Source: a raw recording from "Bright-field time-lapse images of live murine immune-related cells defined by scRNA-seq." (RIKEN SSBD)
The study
The depositors filmed single live mouse cells in bright field, then isolated each with an automated cell picker and assigned its type by single-cell RNA sequencing. One set covers three cell lines (T cell, leukemia, hematopoietic progenitor); the other covers primary blood CD4+ T, CD8+ T and B cells.

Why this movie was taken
It is one of many recordings that pair a cell's appearance with its sequenced type, and was not chosen for any event. This cell was typed as the leukemia line; the three lines were imaged as a mixture (inferred from the file name). Greyscale transmitted light, Nikon Ti2-E, 20x objective, one focal plane, no reporter; brightness is optical contrast and depends on focus. 30 frames, 1 min apart, 0 to 29 min. The field is 32 x 32 µm, enlarged 4x (bicubic) from 100 x 100 px to 0.08 µm per pixel, with one fixed linear contrast and no averaging. The crop appears re-centred on the cell in each frame (inferred), so travel cannot be read. No treatment or stimulus is recorded; medium, temperature and substrate are unknown.

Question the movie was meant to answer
What do the outline, size and internal texture of this cell look like over 29 min, and do they change?

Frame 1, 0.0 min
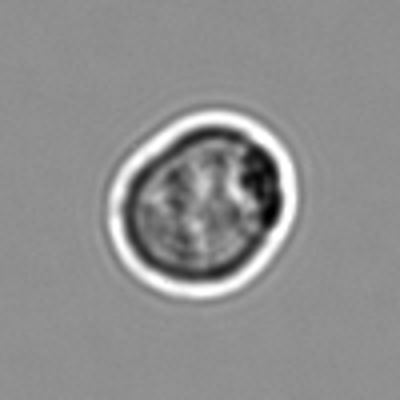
This is a single mouse leukemia-line cell, a blood-lineage cell of the kind usually grown in suspension. Such cells typically have a large nucleus filling most of the volume, with mitochondria, vesicles and the centrosome-Golgi region packed into a narrow cytoplasm. Beneath the membrane, an actomyosin cortex under tension rounds the cell up, and local changes in cortical tension or adhesion let it bulge, bleb or polarise. No stimulus is recorded, so the movie asks how far outline, size and texture vary spontaneously over 29 minutes in a cell whose identity is known from its RNA.

At the start the cell is compact, with an intact-looking edge and no extended protrusions. It is about 13.5 by 11.5 µm, slightly drawn out toward one side and with one flattened flank, so cortical tension probably dominates its shape. Its contents are asymmetric: a dense, granular cap is pressed against the drawn-out side, while the remaining, larger part is paler and mottled, probably mostly nucleus overlain by thin cytoplasm. The cap may be organelles or lipid-rich granules crowded beside an off-centre nucleus, or a cluster of small surface blebs or folds. Without a label, and with contrast depending on focus, one frame cannot separate these or establish whether the cell is polarised for movement.

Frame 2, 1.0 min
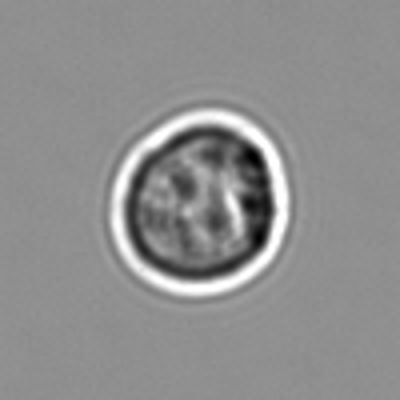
The cell is drawing in the bulge on its cap side and becoming more compact, which suggests that the cortex is still adjusting its tension from minute to minute. The capped side now forms a straighter edge, roughly half a micrometre to a micrometre closer in, while the opposite side keeps its curve. The flattened flank persists but is shorter, with a faint indentation at one end.

The cap has loosened from a nearly continuous mass into several separate dense lumps spread further along the membrane, and a bright boundary still divides it from the paler body. Its contents can therefore rearrange within a minute, as crowded organelles or small surface folds could. Local actomyosin contraction may have flattened this side, but a slight roll of a loosely attached cell would also change the profile and redistribute the lumps. The mottling of the body has changed too, which fits rolling, internal movement or a small focus shift. The cap's persistence makes a real asymmetry more likely, though not necessarily migratory polarity.

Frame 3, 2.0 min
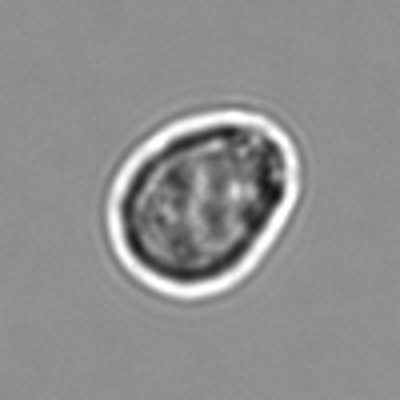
The cell has switched from rounding up to elongating, pushing its capped side out into a blunt nose while the flanks straighten. It is now oval, about 14 by 11 µm, so the drawing-in seen a minute ago was a brief fluctuation rather than the start of lasting compaction. A locally weakened cortex, with contraction along the flanks driving cytoplasm into the nose, could do this, as could actin assembly at that end.

The dense material has moved with the nose and resolved into finer granules and small bright spots, and the sharp boundary beside it has broken up. This fits organelle-rich cytoplasm flowing into the bulge, though surface folds remain possible. Two darker patches in the paler body stay nearly in place, which weakens whole-cell rolling as the explanation. The cell is now polarised in shape, but without travel data the nose could be a leading end or a uropod-like rear.

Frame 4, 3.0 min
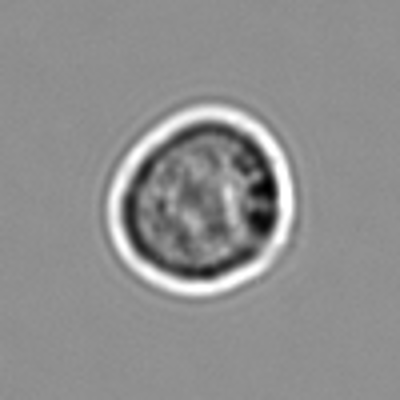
The cell has pulled its nose back within a minute and rounded up again, so the elongation was as short-lived as the drawing-in before it. It is now about 13 by 12 µm, with a broad, gently curved capped side and a shallow indentation where that side meets the lower flank. Renewed cortical contraction around the former nose probably drove its contents back, as when actomyosin reassembles under a bulge; blebs in other cells take about 1–2 min to retract this way [PMC4632591]. A lasting migratory front or uropod now looks less likely.

The dense material has condensed from fine granules into a few lumps against the membrane, again separated from the paler body by a bright margin, perhaps the edge of the nucleus. Here the cap packs as its side flattens, as organelles squeezed between nucleus and cortex would, although surface folds could do the same. The link is not strict, because at 1 min the cap broke into lumps while its side was being drawn in. A small dark spot in the paler body opposite the cap stays nearly in place, arguing against a large roll, but a slight tilt remains possible.

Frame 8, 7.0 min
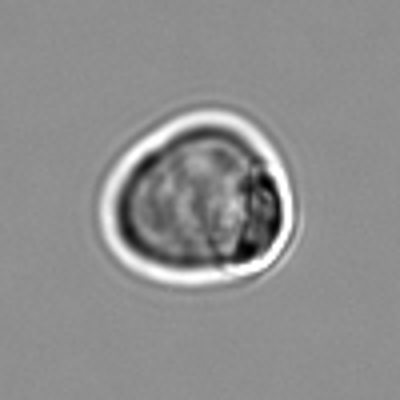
The cell stays rounded for about three minutes, nearly circular at 4 min, then elongates again within the last minute, bulging at the lower part of its capped side. It is now about 13.5 by 11.5 µm, with a shallow indentation in the flank diagonally across from the bulge, where the flank was flattened at the start. A second bulge on the same side suggests a persistent axis with intermittent pushing, so the 3-minute note dismissed lasting polarity too readily. Probably the cortex there is weaker, and contraction of the flanks squeezes cytoplasm into it.

The cap first splits into two dense masses, then gathers by 6 min into a wedge pressing toward the body across a bright, curved margin, and now lines the bulge as a dense band. A wedge seated in a dent of the nucleus could be the centrosome-Golgi region, though surface folds could look similar. Fine arcs cross the bulge and double its lower edge. They could be the edges of a thin, clear lobe or membrane sheet lying nearer focus than the rounded cell body, although an image artefact is not excluded, so the bulge's exact extent is uncertain.

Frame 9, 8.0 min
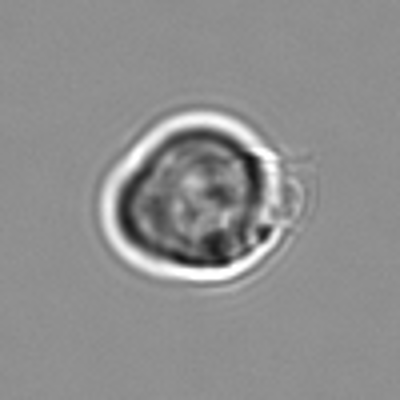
The dense body of the cell draws back from its bulge within a minute, its capped edge now about a micrometre closer in and the body only slightly longer than wide, at about 12.5 by 11 µm. Contraction of a rebuilt actomyosin cortex under the bulge could do this. The indentation in the opposite flank has deepened, so the cortex is pulling unevenly rather than simply rounding the cell.

The cell probably still carries a thin, clear lobe where the bulge was. A faint rounded outline about 4 µm long reaches roughly 3 µm beyond the retracted edge, filled with pale material, and the cell's strong edge contrast stops where it begins. The dense body alone covers about a tenth less area than the cell does in other frames, as it would if some of the cell lay in this lobe. A bleb or a thin membrane sheet fits; an image artefact is less likely but not excluded, and only the straight hairlines beside it look suspect.

The cap has largely cleared from the middle of this side, leaving a smoother rim and two main lumps near the lower flank. Retraction may have pushed organelles sideways or out of focus; folds there may also have smoothed out. A dark patch at the far side holds its place, which argues against a large roll but not a tilt.

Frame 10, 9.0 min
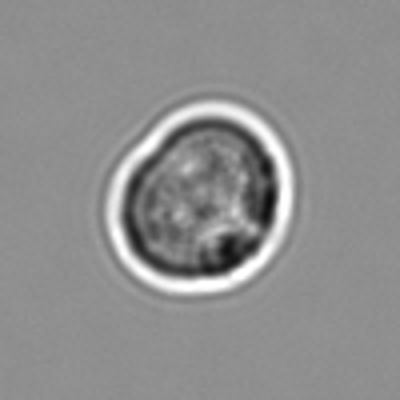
The cell takes its faint lobe back within a minute and regains a smooth, full contour: its capped side curves outward again and the body lengthens and widens to about 13.5 by 11.5 µm. A lobe that appears and is resorbed this quickly fits a bleb, which in other cells retracts over about 1–2 min [PMC4632591], or a short-lived membrane sheet. Cortical tension has probably evened out around most of the perimeter. The indentation opposite the cap persists for another minute, so that flank may be held in by a lasting local contraction or a fold in the nucleus beneath.

The cap has regrouped into a dense wedge against the lower capped flank, bounded by a bright curved margin, with a separate strip further along the membrane. This recurrence favours organelles lodged beside the nucleus, though surface folds remain possible. The dense body's recovery of its usual area supports the view that part of the cell was in the lobe, although a small tilt could account for some of the gain.

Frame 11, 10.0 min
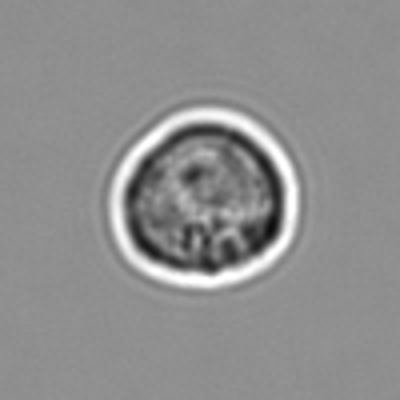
The cell relaxes the indentation opposite its cap, leaving only a flattened flank, and becomes a compact, blunt-sided oval of about 12.5 by 11.5–12 µm. The dent therefore lasted about three minutes, more like a local contraction that has released than a permanent fold in the nucleus.

The cap spreads out of its wedge into separate lumps and short strands along the lower flank, while much of the strip higher on the capped side clears. Its contents have thus shifted around the periphery although the outline bulges little, so cap position and bulging are only loosely linked. Organelles streaming beside the nucleus could do this, but so could a partial roll. A bright spot in the paler body has given way to a dark one in nearly the same place, as small structures can when they cross the focal plane, so tilt or vertical movement is now harder to exclude. A tiny peak in the edge beside the lumps could be a surface fold.

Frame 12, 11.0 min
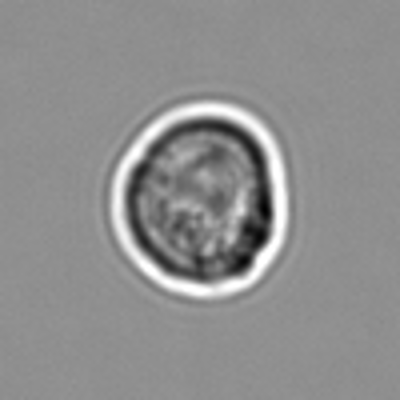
The cell changes its direction of elongation instead of settling into the compact oval: its capped side draws in and straightens while it lengthens along that side, becoming about 13 by 11.5 µm. Contraction of the cortex on the capped side, pushing cytoplasm along the cell, would do this at roughly constant volume, though a roll could also bring a longer profile into view.

The cap packs again into dense masses along the lower capped flank, behind a bright margin. A shallow notch now cuts the outline between two of these masses. Because the lumps line up with small bulges of the edge, at least part of the cap is probably surface folds or small blebs, so the 9-minute note leaned too far toward organelles alone. The strands beside them give way to finer granules deeper in the body, and the dark spot in the paler part fades, which fits tilt or vertical movement as well as internal flow. A slight shoulder on the opposite flank suggests that the former dent has not fully relaxed.

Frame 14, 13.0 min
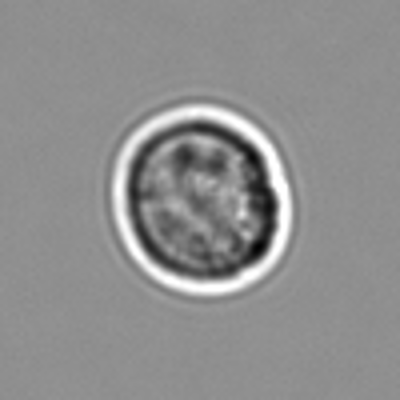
The cell rounds off and then lengthens in a new direction, toward the lower part of its capped side. By 12 min, at about 13 by 12 µm, the notch between the cap masses and the shoulder on the opposite flank have smoothed out, so the former dent now looks fully relaxed. At 13 min the cell is about 13 by 11.5–12 µm, with its long axis swung by about 60°, and a straighter upper capped flank meets a slight bulge at the middle of that side at a small step. Such local give fits a cortex whose tension varies along this side.

The cap spreads from the lower flank up the whole capped side, first as separate masses with bright spots between them, then as a scalloped band. The scalloping partly follows the edge, which again favours surface folds or small blebs, though the brief bright spots could be vesicles or gaps between folds. One dark patch in the paler body stays nearly in place while another appears beside it, arguing against rotation in the image plane, but tilt or vertical movement remains possible.

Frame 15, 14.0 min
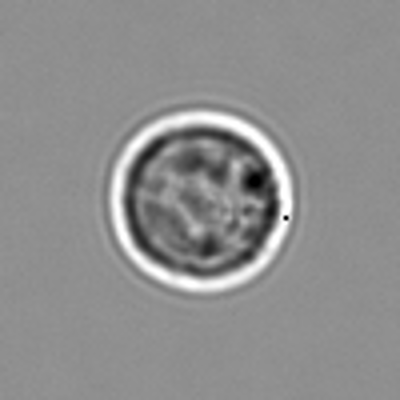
The cell evens out its outline, drawing in the small bulge and losing the step beside it, and becomes nearly circular at about 12 µm across. Its long axis shortens while the short one widens slightly, so it probably redistributes its contents under a more uniform cortical tension rather than shrinking. Only a very shallow dent remains in the lower edge.

The scalloped band along the capped side breaks up as the edge smooths, as surface folds or small blebs would when the membrane flattens. It leaves one compact, dense spot, roughly 1.5 µm wide, just inside the upper capped flank, and fine granules lower down. The spot could be packed organelles or a granule, but also a fold or bleb on the upper or lower surface seen face-on. Two dark patches in the paler body shift only slightly, so a large roll is unlikely, though tilt or a focus change remains possible. The pinpoint in the bright halo is probably a pixel artefact, not shed material.

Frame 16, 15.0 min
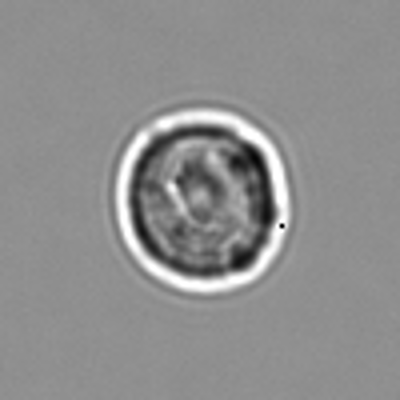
The cell breaks its even, circular outline within a minute: its capped side draws in and straightens, narrowing the cell to about 11.5 µm while its other axis stays near 12–12.5 µm. Shallow notches appear at both ends of this side, and another small one on the far upper edge, so cortical tension is again uneven. The 14-minute rounding was another brief state, not a settled one.

The compact spot no longer stands alone. A dense band now lines the straightened edge, with a lump just inside its upper end and a larger mass at the lower corner beside a notch. The cap's return as the edge roughens repeats the pattern at 11 minutes and again favours surface folds or small blebs, although packed organelles may contribute.

In the paler body, a faint line sharpens into a bright streak about 3 µm long, bordering a darker oval. It could be a nuclear groove or a surface fold, but a tilt or focus change could also have brought it into view.

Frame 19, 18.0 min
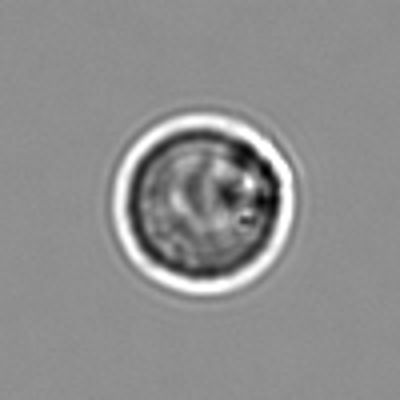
The cell recovers a nearly circular outline, as its capped side pushes out again and the notches there smooth away by 16 min. It is slightly oval for one frame at 17 min, about 13 by 12 µm, and about 12 µm in both directions at 18 min. Cortical tension has probably evened out around most of the perimeter, although the upper capped flank is slightly flattened at 18 min.

The cap leaves the lower corner by 16 min, gathers at the middle of the capped side at 17 min, and then shows dark lumps and bright spots reaching about 4 µm into the body. Because this happens behind a mostly smooth edge, folds at the rim cannot explain it all; organelles or vesicles beside the nucleus regain ground, though folds or blebs on the upper or lower surface remain possible. A fine line just outside the upper capped flank at 18 min could be a thin membrane edge, as at 7–8 min, or an artefact.

The bright streak disappears by 17 min, and a broader crescent lies near its place at 18 min. This suggests a nuclear groove moving through focus, probably with slight tilt, rather than a newly formed structure.

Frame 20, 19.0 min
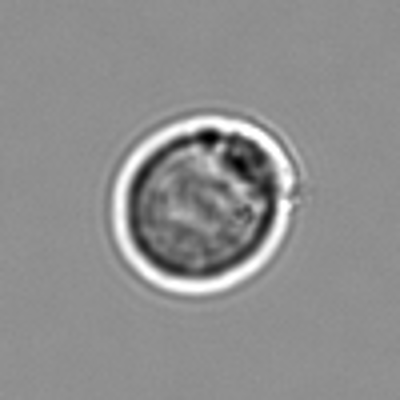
The cell gives up its near-circular outline and bulges again, this time at the upper part of its capped side, becoming about 13 by 11.5 µm as the flanks on either side straighten. Cap and bulge have moved together: the dense material has shifted toward the same upper flank, and the markings of the paler body appear to turn by about 30° in the same sense. As with the noses at 2 and 7 min, the tip of the bulge lies within about 15° of the middle of the cap. The bulging place therefore seems tied to the cap, as a persistent pole of the cell would be, and part of its apparent shift is probably the cell turning.

The dense material that reached into the body withdraws into a wedge within the bulge, behind a bright, nearly straight margin. Organelles packed between the nucleus and cortex would look like this, as would a clustered set of surface folds. A separate lump, about 1.5 µm wide, appears at the upper edge beside a shallow notch, which suits a fold or small bleb at the bulge's base. The doubled, broken edge outside the bulge may be another thin, clear lobe or membrane sheet, though an artefact is possible; it does not by itself show membrane rupture or shedding.

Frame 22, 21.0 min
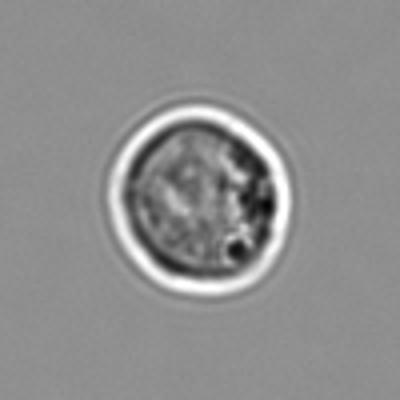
The cell pulls its upper capped bulge back within a minute, rounds to about 12–12.5 µm, then by 21 min straightens that same flank and lengthens slightly toward the lower capped side. Cortical tension has probably recovered where the cortex had given way, shifting contents along the capped side.

The cell also appears to turn back by about 25–30° as the bulge goes. The wedge becomes a band along the middle of this side by 20 min, its bright margin turned from oblique to nearly upright, and the markings of the paler body turn by a similar angle in the same sense. Cap and body turning together point to a partial roll in the image plane, although internal flow could contribute.

Rolling does not explain the cap's further spread into lumps along nearly the whole side at 21 min. The lump beside the former bulge is gone, while another near the lower edge sharpens into a compact spot about 1.5 µm wide. It lies just inside the rim, so it could be a large granule or packed organelles, or a bleb seen face-on.

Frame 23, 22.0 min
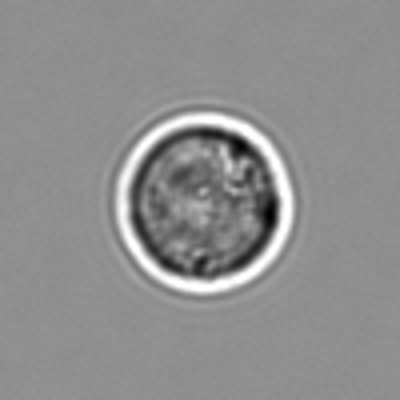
The cell evens out its cortical tension again and returns to a nearly circular outline about 12 µm across. The lengthening toward the lower capped side therefore lasted only about a minute.

As the edge smooths, the cap breaks up, as it did at 14 min. A dense wedge remains at the upper capped flank and a lump at the middle of that side, with fine, curled strands between them reaching into the body. Flattening of surface folds or small blebs would do this, but organelles dispersing or leaving focus could too.

The compact spot near the lower capped edge is gone, and a smaller dense body with bright flanks now sits at the bottom rim, over a very slight notch. If it is the same structure, it moved about 3 µm along the rim while the two cap masses stayed nearly in place. That argues against a rigid roll in the image plane and suits a fold or bleb carried along the surface, though a separate structure may simply have appeared. The pale streak has faded too, so tilt remains possible.

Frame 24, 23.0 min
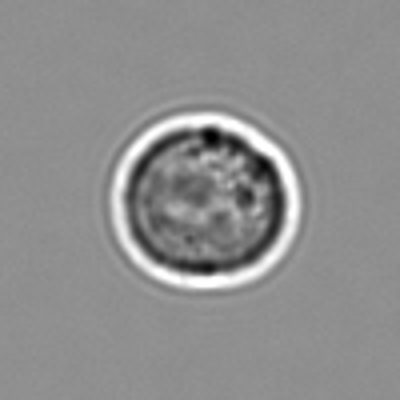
The cell loses its even roundness again, widening slightly toward the capped side and shortening across it, to about 12.5 by 11.5–12 µm. A shallow indentation forms in the upper capped flank between two dense masses, so the cortex is probably pulling inward there while the membrane on either side holds its place or bulges.

The curled strands give way to fine bright granules beneath this indentation. The mass at the upper edge, about 1.5 µm wide, slightly distorts the outline, as a surface fold or small bleb would. Another round, dense body now lies about 3 µm inside the rim; it could be a vesicle, granule or organelle cluster, but also a bleb seen face-on. The cap probably mixes surface and internal structures.

If the two edge masses are those of a minute ago, they slid about 2–3 µm along the rim in the same direction while the bottom body stayed nearly in place and merged into the edge. That again argues against a rigid in-plane roll, though either mass may be new.

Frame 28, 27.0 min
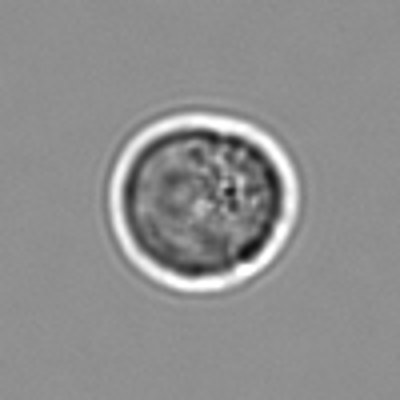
The cell makes one more short push on its capped side. The side draws to a blunt point at 24 min, becomes a nose at 25 min (about 12.5 by 11.5 µm) and is withdrawn by 26 min. Cortical yielding followed by renewed contraction remains a likely cause. The cell does not round up at once: at 26 min it is oval along a different axis, about 13 by 11.5 µm, and at 27 min it is still slightly oval.

The cap changes more lastingly. At 24 min a field of fine dark and bright granules, reaching 5–6 µm into the body, already lies beside the dense edge mass; the mass then fades and the granules persist through both the push and the withdrawal. That favours vesicles or organelles spread beside the nucleus over folds at the rim, although ruffles on the upper or lower surface could look alike. The cap and the granules may be one organelle-rich region seen at different tilts.

A separate dark patch in the lower body, if it is one structure, shifts about 1–2 µm per minute toward the lower capped flank, ending at the edge beside a notch at 27 min. The granule field stays on the upper capped side, so a rigid in-plane roll cannot explain this. A bleb or fold travelling over the surface fits well, but an organelle cluster reaching the cortex, or new structures appearing in turn, remains possible.

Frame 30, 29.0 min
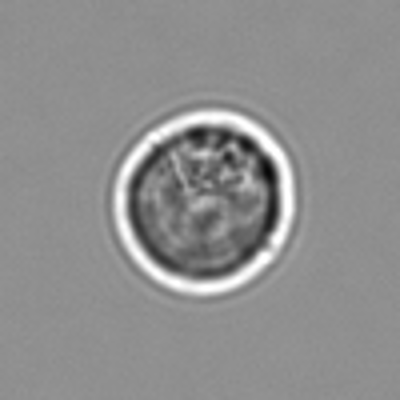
The cell rounds up once more, and its granule-rich region shifts toward the upper flank. By 28 min it is almost circular at about 12 µm, and at 29 min it is only slightly angular, so cortical tension has probably evened out again. The patches of the paler body shift slightly, by perhaps 10–20°, in the opposite sense to the granule field. One rigid turn in the image plane therefore does not explain the shift; granules moving beside the nucleus, or tilt, fit better.

If the dense edge mass is one structure, it moves about 2–3 µm back along the rim by 28 min, in the same sense as the paler body, then disappears. That suits a bleb or fold being carried along and resorbed, or a body leaving focus, and the steady drift toward the lower capped flank seen up to 27 min did not continue. By 29 min dark lumps line the upper capped edge. A thin straight line there and small edge nicks could be membrane folds or artefacts.

Over 29 minutes the cell keeps its size and asymmetry while outline and texture fluctuate, without division, sustained protrusion or visible rupture. Whether the cap is internal or on the surface remains unresolved.

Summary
This leukemia-line cell probably holds its rounded form through tension in its actomyosin cortex, and local yielding and contraction would explain its brief shape changes. It starts compact, with a dense cap on one side of a paler, probably nucleus-filled body. The capped side pushes out a nose at 2 min and retracts it by 3 min. It bulges again at 7, 19 and 25 min, each time withdrawing within about a minute, within the 1–2 min that blebs take to retract in other cells [PMC4632591]. At 8 min, as the dense body draws back, a faint clear lobe about 4 µm long, probably a bleb or thin membrane sheet, remains outside it and is gone by 9 min. The opposite flank is indented from 7 to 9 min and relaxes at 10 min. Between these episodes the cell is nearly circular, as at 4, 14, 18, 22 and 28 min.

The cap repeatedly splits, spreads and regroups. From 24 min a granule field extends into the body, and by 29 min it lies nearer the upper flank. The cell appears to turn by about 30° at 19 min and back by 20 min, so partial rolling contributes to some rearrangements; tilt may contribute to others. The bright rim around the cell keeps nearly the same width, so a large focus drift is unlikely. No division, sustained protrusion or visible rupture occurs.

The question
The movie answers this partly. Outline and size are clear: the cell is mostly between 11.5 and 13.5 µm across, reaching about 14 by 11 µm at 2 min, and its outlined area stays near 118 µm², usually within about 5%, with no lasting change, although one focal plane cannot give volume. The exception is 8 min, when the dense body alone covers about a tenth less. The outline varies reversibly, from drawn out toward the cap (0 min) to dented (8 min), oval (13 and 26 min) and nearly round again (22 and 28 min).

Texture clearly changes, from a compact cap (0 min) to a band (13 min), lumps with a dark spot (21 min) and fine granules (24–29 min). What these structures are remains unresolved. The fine lines at 7–8, 18–19 and 29 min may be thin membrane or image artefacts; another cell of this line shows similar fine wisps at its edge, at a place where it has a nose a minute later.

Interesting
1. The clearest bulges recur beside the cap. At 2, 7 and 19 min the tip lies within about 15° of the cap's middle, although the cap itself shifts by about 60° between 7 and 19 min. This could mean a persistent pole, with a weak or actin-active cortex beside crowded organelles; in migrating T cells, endo-lysosomes gather at the rear uropod [PMC13503823]. I am fairly sure of the recurrence, unsure of the cause. Film labelled actin, myosin, lysosomes and membrane at intervals of seconds, with and without myosin inhibition; a membrane bulging ahead of actin would indicate blebbing.

2. Dense bodies about 1.5 µm wide appear and disappear near the rim, and some seem to move along it (21–23 and 24–28 min). They could be blebs or folds, or organelle clusters. My confidence that they are the same structures between frames is low. Fast three-dimensional imaging with membrane and organelle dyes would test this.

3. The granule field spreads 5–6 µm into the body from 24 min, while the dark cap fades, and persists through a push and withdrawal. It could be organelles redistributing beside the nucleus, or the same organelle-rich region seen at another tilt; a rounder cell of this line keeps a one-sided crowd of granules through its whole recording. Confidence is moderate for the change, low for its cause. Track nucleus, centrosome and lysosomes in three dimensions, with and without microtubule disruption.

